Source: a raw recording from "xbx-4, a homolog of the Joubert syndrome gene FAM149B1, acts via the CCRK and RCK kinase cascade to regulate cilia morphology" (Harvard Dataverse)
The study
XBX-4 is the worm homolog of the Joubert syndrome protein FAM149B1. The authors filmed GFP-tagged XBX-4 in sensory cilia of live worms, wild type or mutant for dyf-18 (the worm CCRK kinase), in amphid neurons (head), phasmid neurons (tail) and the olfactory neuron AWA.

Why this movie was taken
It is one of many recordings made so that any particle movement could be examined by kymograph and measured. All recordings were deposited, including ones filed as not moving or discarded, so movement should not be assumed. This one shows a wild-type head at the amphid cilia. Grey is GFP::XBX-4, expressed from the xbx-4 promoter (promoter and tag order inferred from the file name); dendrites and tissue autofluorescence may also appear. Single plane, one channel (488 nm), 337 frames 0.301 s apart, 0 to 101.1 s; 512 x 512 px, 0.133 µm per pixel. No stimulus recorded; age, immobilisation and orientation unknown. Lightly smoothed, gamma 0.5, fixed contrast, no bleach correction; the brightest spots may clip. Probably motion-aligned by the authors, so shifting black edges and whole-image jumps or rotations can be artefacts. No structures are labelled.

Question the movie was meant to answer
Where is GFP::XBX-4 in wild-type amphid cilia, and does any of the signal move over time; if so, in which direction and how fast?

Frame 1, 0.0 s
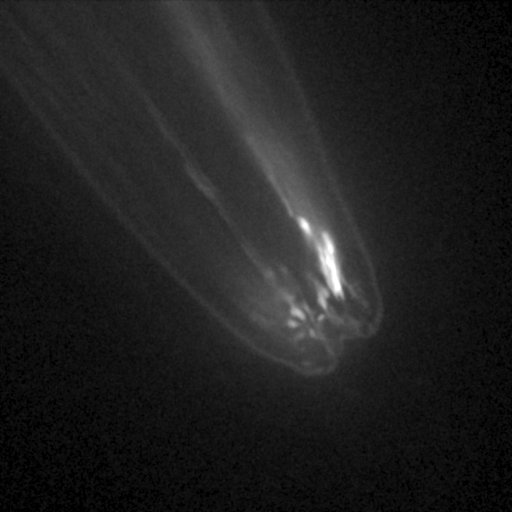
The amphid is the worm's main chemosensory organ. Its neurons send dendrites forward from cell bodies farther back in the head, and each dendrite ends near the nose in one or two cilia. The channel cilia lie bundled in a glial pore open to the outside. Cilia make no protein of their own, so intraflagellar transport (IFT) supplies them: in these neurons trains driven by kinesin-II and OSM-3 are known to move tipward at about 0.75 µm/s in the middle segment and 1.2 to 1.3 µm/s in the distal segment, and dynein returns them at about 1.1 to 1.35 µm/s (PMC3112216). XBX-4 is homologous to a Joubert syndrome protein, and the wider study compares it with loss of the CCRK kinase DYF-18. The recording tests whether XBX-4 rides such trains, diffuses or stays put.

At the start, GFP::XBX-4 is strongly concentrated at one amphid's endings, filling a bundle of closely packed streaks about 9 µm long that point toward the nose tip, as expected for cilia. A bright spot lies just behind, and a dimmer strand runs forward from it to the bundle's inner side, so it is probably a swollen ciliary base or dendrite ending whose cilium joins or passes beside the bundle. The dendrites behind are much dimmer, so the protein is enriched at the ciliary end. Weaker short wedges ringing the mouth, and a faint branched process between the bundle's tip and the lip, may be labial or cephalic sensory endings, or autofluorescence. One frame cannot reveal transport, and overlapping cilia could hide individual particles.

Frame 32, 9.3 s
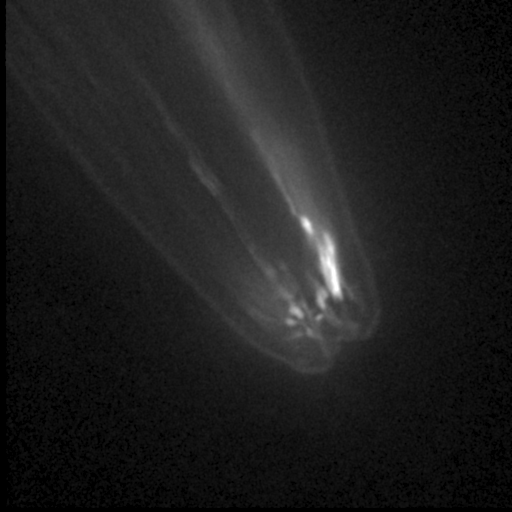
The amphid cilia hold a stable pool of GFP::XBX-4: over 9 s the protein keeps filling the same bundle, and the bright ending just behind it stays in place. At the known anterograde IFT speeds, a train could cover most or all of the 9 µm bundle in this time, yet following the streaks frame by frame shows no spot moving tipward or back. That does not exclude transport. Small trains could be lost among the overlapping cilia, the brightest stretches are clipped, and XBX-4 could also exchange by diffusion without changing the overall pattern.

The elongated swelling along the dimmer process on the opposite side also stays put relative to the nose, so it behaves as a fixed structure rather than travelling cargo. In the last second or two the base half of the bundle dims by about a fifth, while its tip half and the mouth wedges lose only 6 to 7%, and the branched process near the lip, clear a few seconds earlier, begins to fade as the head starts to turn. Dimming of one half together with a change at the lip probably means that part of the tissue left the focal plane, on top of bleaching, rather than that XBX-4 left the cilia.

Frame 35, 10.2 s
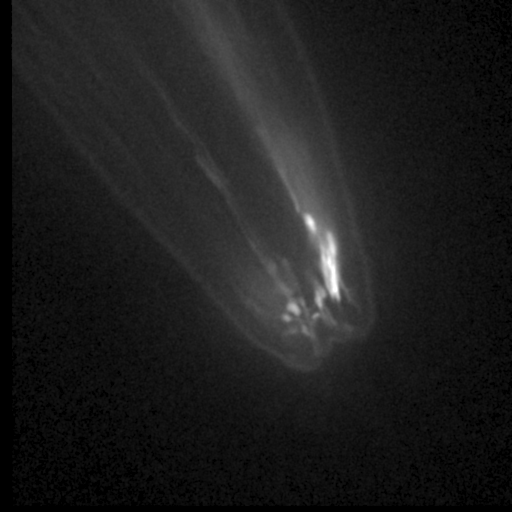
The head bends while the cilia keep their GFP::XBX-4 in place. In 0.9 s the bundle, the bright ending just behind it and the mouth wedges swing together by about 4 to 5 degrees and keep roughly the same spacing. The swelling on the opposite process, which lies farther back, swings the same way but less. A turn that is larger at the nose than behind it is a real bend of the head, probably from a small muscle contraction, and not a product of aligning the images. The finely branched process near the lip blurs as the lips change outline, and streaks within the bundle become easier to separate, so tissue shifted through the focal plane rather than XBX-4 redistributing.

At known anterograde IFT speeds, a train would advance only about 0.6 to 1.2 µm in this 0.9 s. No spot visibly advances along a streak relative to its neighbours, but so short an interval is a weak test for transport among overlapping cilia.

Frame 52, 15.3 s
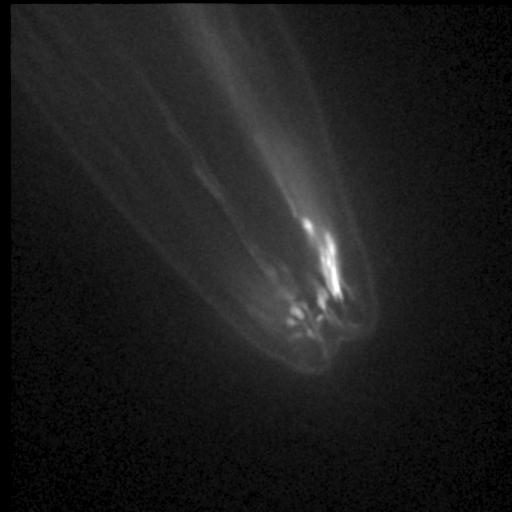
The head relaxes back from its bend while the amphid cilia keep their GFP::XBX-4 pool. The turn peaks at about 6 degrees near 10.8 s, holds for roughly 2 s, then reverses to within 1 to 2 degrees of the starting pose by 15.3 s. The bundle, the ending behind it, the mouth wedges and the opposite process all follow, so this is tissue movement, not cargo moving within cells. A fast bend followed by a slower return suits a muscle contraction and relaxation. The ending is about 9% dimmer by the end and the branched process near the lip stays faint, as expected while the head is tilted out of its earlier focal plane, with some bleaching.

In these 5.1 s a train at known anterograde speeds would advance about 3.6 to 6.6 µm, roughly half the bundle. The bright stretches within the streaks instead stay near the same positions along the cilia, and none can be followed tipward or back. Most visible XBX-4 therefore behaves as a standing pool, held there or replenished as fast as it leaves. A small moving fraction could still be hidden beneath it, and the head motion makes this interval a poor one in which to look for it.

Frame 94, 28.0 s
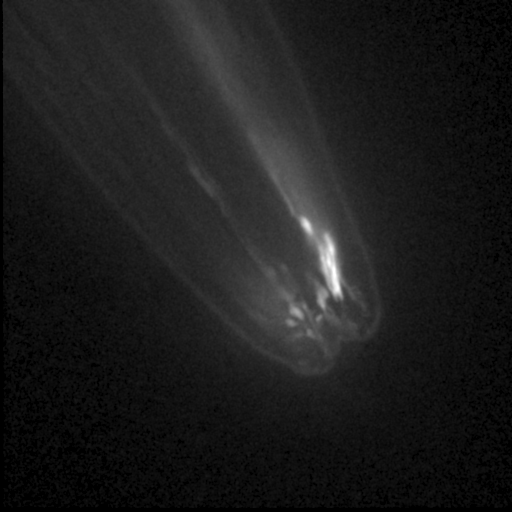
The head settles and the amphid cilia hold their GFP::XBX-4 for another 12.7 s, long enough for a train at known anterograde speeds to cross the whole bundle. The nose finishes its return by about 16.5 s and then stays within half a degree, so the cilia can be followed frame by frame. No slanted track of a moving spot appears along the streaks in either direction. The bright stretches keep their places, and the ending behind the bundle stays at the front of its dim dendrite-like process, which fits a dendrite tip or ciliary base. By the end the bundle is about 2 to 10% dimmer along its length, and bleaching could explain that. This strengthens the case for a standing pool, although trains much weaker than the standing signal would still be missed, especially where the brightest stretches clip.

Between about 16 and 18 s, as the head comes to rest and the lips sharpen, the faint, finely branched process between the bundle's tip and the lip comes back in the place where it lay before the bend, then persists. Its return with the head's pose means that it moved back into focus, rather than a cilium growing or XBX-4 flowing out. It could be a sensory ending or autofluorescent lip tissue.

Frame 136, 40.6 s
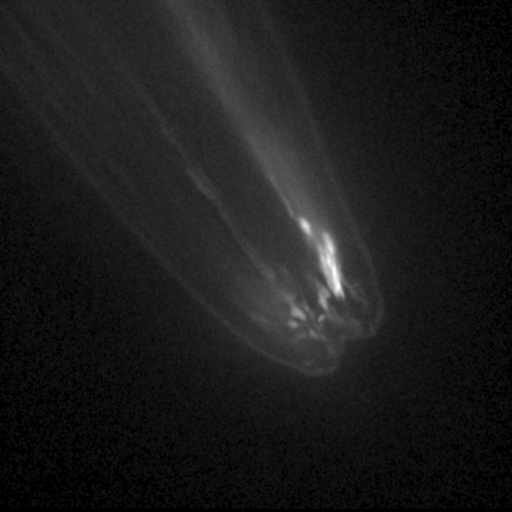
The amphid cilia show no clear redistribution of GFP::XBX-4 over these 12.6 s. The head is almost still until about 37 s, and in that time no spot moves along the streaks in either direction. It then turns by about 3 degrees, opposite to the earlier bend, and holds there, carrying the cilia with it. The same streaks stay bright along the bundle, and the ending behind it stays at the front of its process. Bundle, ending and mouth wedges all dim by roughly 6 to 13%, with no edge of loss spreading from base or tip, so bleaching with a small focus change explains this better than net export. Steady brightness cannot separate anchored XBX-4 from XBX-4 that enters and leaves at equal rates; recovery after bleaching just part of a cilium could.

On the opposite side, the process between the swelling and the mouth becomes easier to follow, while the swelling keeps its place. A slight tilt probably brought more of that process into focus, as nothing visibly moves along it. The branched process near the lip also persists, which fits a fixed structure but does not identify it.

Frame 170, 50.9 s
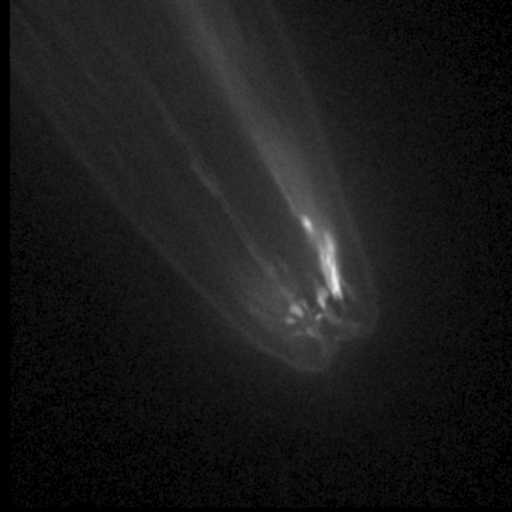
The nose turns repeatedly while the amphid cilia keep the same layout of GFP::XBX-4. The head swings about 4 degrees one way by 43 s, drifts back by about 47 s, and begins another quick turn just before 50.9 s. The streaks and the ending behind the bundle keep their places; the swelling on the opposite process slides only about half a micrometre relative to the bundle, as bending tissue would.

The dimming is uneven. The base half of the bundle loses about 23% and the ending behind it about 17%, much of it between 43 and 45 s as the head turns, while the tip half, the dendrites and the mouth wedges lose only about 5 to 7%. Loss of XBX-4 from the ciliary base would look similar, but no gap or bright front travels along the bundle, and the same half dimmed and recovered with the bend at about 10 s. The base half has therefore probably tilted out of focus.

The notch between the lips becomes shallower, the outer edge on the bundle's side blurs, and the branched process near the lip fades, mostly after 43 s. That it fades as the lips change supports the earlier reading that tilt controls its visibility, rather than growth or XBX-4 flow.

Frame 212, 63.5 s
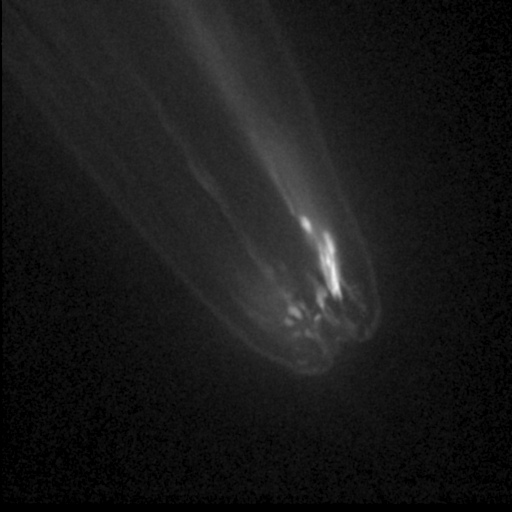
The head makes a second strong bend and relaxes, while the amphid cilia keep their GFP::XBX-4 in place. The nose turns by 5 to 7 degrees within about 3 s, peaking near 53 s, then returns over about 5 s and is still by 59 s. This repeats the quick bend and slower return that began at about 9 s, some 42 s earlier.

As the head settles, the base half of the bundle brightens by about 20% and the ending behind it by about 8%, while the tip half and the mouth wedges go on dimming. Bleaching cannot brighten anything, and no bright front enters from the base, so the base half has most likely come back into focus rather than gained XBX-4. The lip outline on the bundle's side sharpens, the notch between the lips deepens, and between about 59 and 63 s the finely branched process returns close to where it faded. A structure that disappears and returns in place with the head's pose is better explained by focus than by shrinking and regrowing, or by XBX-4 draining and refilling.

Once the head is still, no spot can be followed along a cilium in either direction. After a minute, the visible XBX-4 still behaves as a standing pool. Whether its molecules are anchored or turning over, with weak IFT beneath, remains open.

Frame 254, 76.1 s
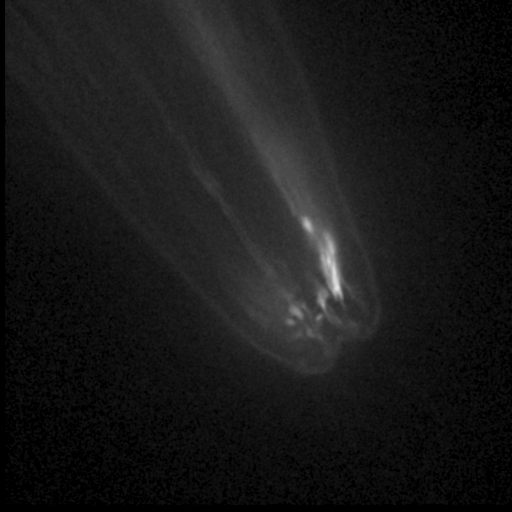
The amphid cilia keep their GFP::XBX-4 where it was through a still period and then a new tilt. Until about 70 s the head barely moves, and no spot can be followed along the cilia in either direction. Then the lip on the bundle's side blurs, the notch between the lips becomes shallower, and most of the finely branched process fades between about 70 and 73 s, leaving a short stretch beside the bundle's tip. The head turns sideways by only 1 to 2 degrees, so much of this tilt is probably in depth. Meanwhile the process on the opposite side sharpens between the swelling and the mouth. Structures on the two sides changing focus in opposite ways again argues against XBX-4 moving into or out of these processes.

The base half of the bundle and the ending behind it dim by 20 to 25%, lowest near 74 s and already recovering slightly by 76 s, while the tip half loses about 11% and the mouth wedges about 7%. The base half dimmed in the same way with earlier tilts, so it probably lies at a depth that leaves the focal plane first; bleaching adds a slower loss everywhere. The standing pool still dominates, and a smaller moving fraction remains neither shown nor excluded.

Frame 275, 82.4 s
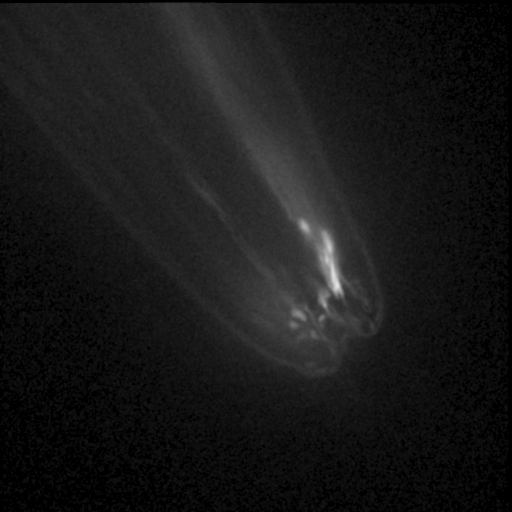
The nose tilts back again while the amphid cilia hold their GFP::XBX-4 in place. The lip on the bundle's side sharpens and the finely branched process beside the bundle's tip reappears by about 79 to 81 s where it faded before. Only then, between about 80.5 and 82 s, does the whole head swing sideways, by about 4 degrees. On the opposite side, the swelling becomes thinner and fainter. The branched process has now come back in place again with the lip sharpening, which makes growth or an XBX-4 influx still less likely.

The base half of the bundle also recovers, peaking near 81 s and ending about 14% brighter than it began, while the tip half and the mouth wedges dim by 3 to 5%. As with the earlier recoveries, return to focus explains this better than import, because the lip structures come back with it and no front moves up the cilia.

The wedges around the mouth keep the layout they have had since the start, pointing inward. That radial layout would suit labial sensory endings, which are known to ring the mouth, but autofluorescent mouth lining could look similar.

A train at known anterograde speeds would advance about 4.4 to 8.2 µm in this time. The bundle's streaks stay put and no spot can be followed along them, so slight IFT-borne traffic remains unresolved.

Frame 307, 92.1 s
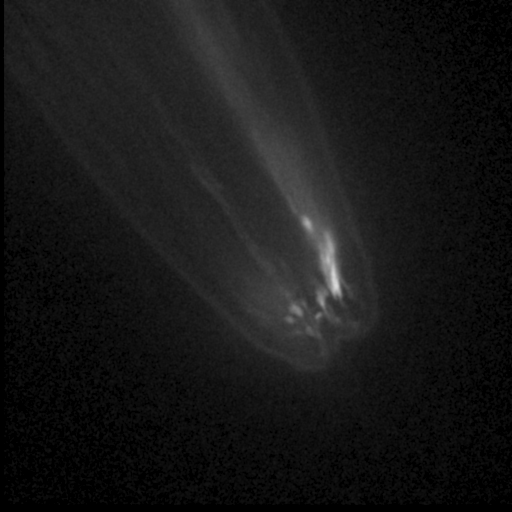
The head starts a third strong bend while the amphid cilia keep their GFP::XBX-4 pool in place. The nose drifts slowly for most of these 9.7 s, then from about 91 s swings quickly through 3 to 4 degrees and is still turning at the end. Quick bends also began at about 9 and 50.5 s, so they recur roughly every 41 s. As a guess, they could be the anterior body contraction of the defecation programme, which is known to repeat every 45 to 50 s at 20 °C (PMC2409367), but nothing in this field shows the gut or an expulsion.

The finely branched process beside the bundle's tip stays visible until about 89 s, then fades as the lip on the bundle's side blurs, leaving only a short stretch. Meanwhile the swelling on the opposite process broadens again at its old position. This repeats the earlier focus changes, so tilt explains it better than XBX-4 moving between structures.

The base half of the bundle dims by about a quarter and the tip half by about 5%, the uneven pattern seen in earlier tilts. A train at known anterograde speeds could cover about 7 to 13 µm in this time, most or all of the bundle, but no spot can be followed along a cilium. The visible XBX-4 still behaves as a standing pool, whether anchored or exchanging, and weak IFT traffic beneath it is not excluded.

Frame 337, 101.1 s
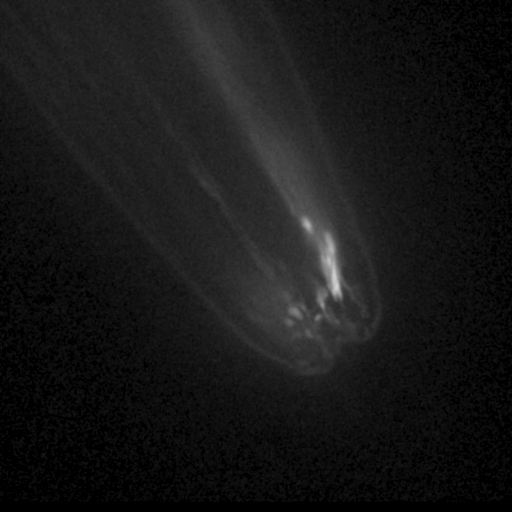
The head completes its third bend and relaxes, and the amphid cilia end the recording with GFP::XBX-4 still filling the same bundle. The turn peaks at about 4 degrees near 94.5 s and has mostly reversed by 99 s, again a quick bend with a slower return. The lip on the bundle's side sharpens, the notch between the lips deepens, and from about 97 s the finely branched process beside the bundle's tip reappears where it had faded. The swelling on the opposite process, broad at 96.6 s, narrows over the same seconds. This fourth return in place, again matched to the lip's focus, strongly favours a fixed structure crossing the focal plane over growth or an influx of XBX-4. The base half of the bundle rebrightens by about 12% with it, while the tip half goes on dimming by about 5%.

The bundle's streaks and the ending behind it keep their places. Over the whole recording, XBX-4 is concentrated along the cilia as a standing pool. Kymographs drawn along the streaks from every frame show no directed tracks tipward or back in the periods when the head was still, so there is no direction or speed to give. Artificial trains carrying about 5% of the standing signal would have stood out there; weaker traffic, or diffusion, would not. Photobleaching recovery would be needed to separate anchoring from exchange.

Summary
Amphid neurons sense chemicals through cilia at their dendrite tips. Cilia make no protein, so they import it by IFT or diffusion and can retain it by binding. Here GFP::XBX-4 is concentrated in one amphid's cilia, a bundle about 9 µm long pointing toward the nose tip, and in a bright ending just behind; the dendrites are much dimmer. That pattern is present at 0.0 s and still there at 101.1 s. All structures lose about 40 to 55% of their signal, mostly by bleaching. On top of that, the base half of the bundle and the ending behind it dim and rebrighten several times, while the tip half fades smoothly. These dips accompany head movement and changes at the lip and no front spreads along the cilia, so focus explains them better than export and import. The head bent strongly three times, from about 9, 50.5 and 91 s, each time turning the nose 4 to 7 degrees quickly and returning over several seconds, with smaller turns at about 37, 42 and 81 s. A fine branched process beside the bundle's tip faded at about 9 to 11, 43 to 51, 70 to 73 and 90 to 93 s and returned in place at about 16 to 18, 59 to 63, 77 to 81 and 97 to 99 s. XBX-4 therefore behaves as a standing pool, either retained or exchanging at balanced rates.

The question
The movie answers where clearly: GFP::XBX-4 is enriched along the amphid cilia and in the ending behind them, from 0.0 to 101.1 s. On movement, kymographs along three paths through the bundle, using every frame, show no directed tracks tipward or back while the head was still (0 to 8, 17 to 37 and 57 to 70 s), so there is no direction or speed to report. Artificial tipward trains of about 1 µm/s carrying 5% of the standing signal would have been seen; at 2% they could not be told reliably from the background. The visible displacements are shared by neighbouring structures. They are larger at the nose than farther back, so they are bending of the head rather than an alignment artefact. This does not show that XBX-4 is immobile: cilia overlap, the brightest stretches clip during roughly the first 40 s, and weak trains or diffusion would be missed.

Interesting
1. XBX-4 is uneven along the bundle, with bright stretches that hold their positions. They could mark binding sites or ciliary subregions, or simply overlapping cilia. I am fairly sure they persist, but unsure why. Expressing the fusion in one neuron with a transition-zone or tubulin marker, then bleaching part of that cilium, would separate overlap from enrichment and retention from exchange.

2. The bright ending sits at the front of a thin process, and a dim strand about 2 µm long joins it to the bundle's inner side. It is probably a ciliary base or periciliary region set farther back than the others, with its cilium running into or beside the bundle. The strand is clear; the identity is a guess. Base and cell-specific markers would test it.

3. The quick head bends recur about every 41 s. The defecation programme, which includes an anterior body contraction, repeats every 45 to 50 s at 20 °C (PMC2409367), so it is a possible cause, but three bends with no view of the gut are thin evidence. A wider field showing the intestine and anus would decide.

4. Short wedges ring the mouth, and a fine branched process lies near the lip. They could be labial or other sensory endings containing XBX-4, or autofluorescent tissue. I am fairly confident that focus controls the process's visibility, but not what it is. Worms lacking GFP and neuron-specific markers, imaged as z-stacks, would decide.

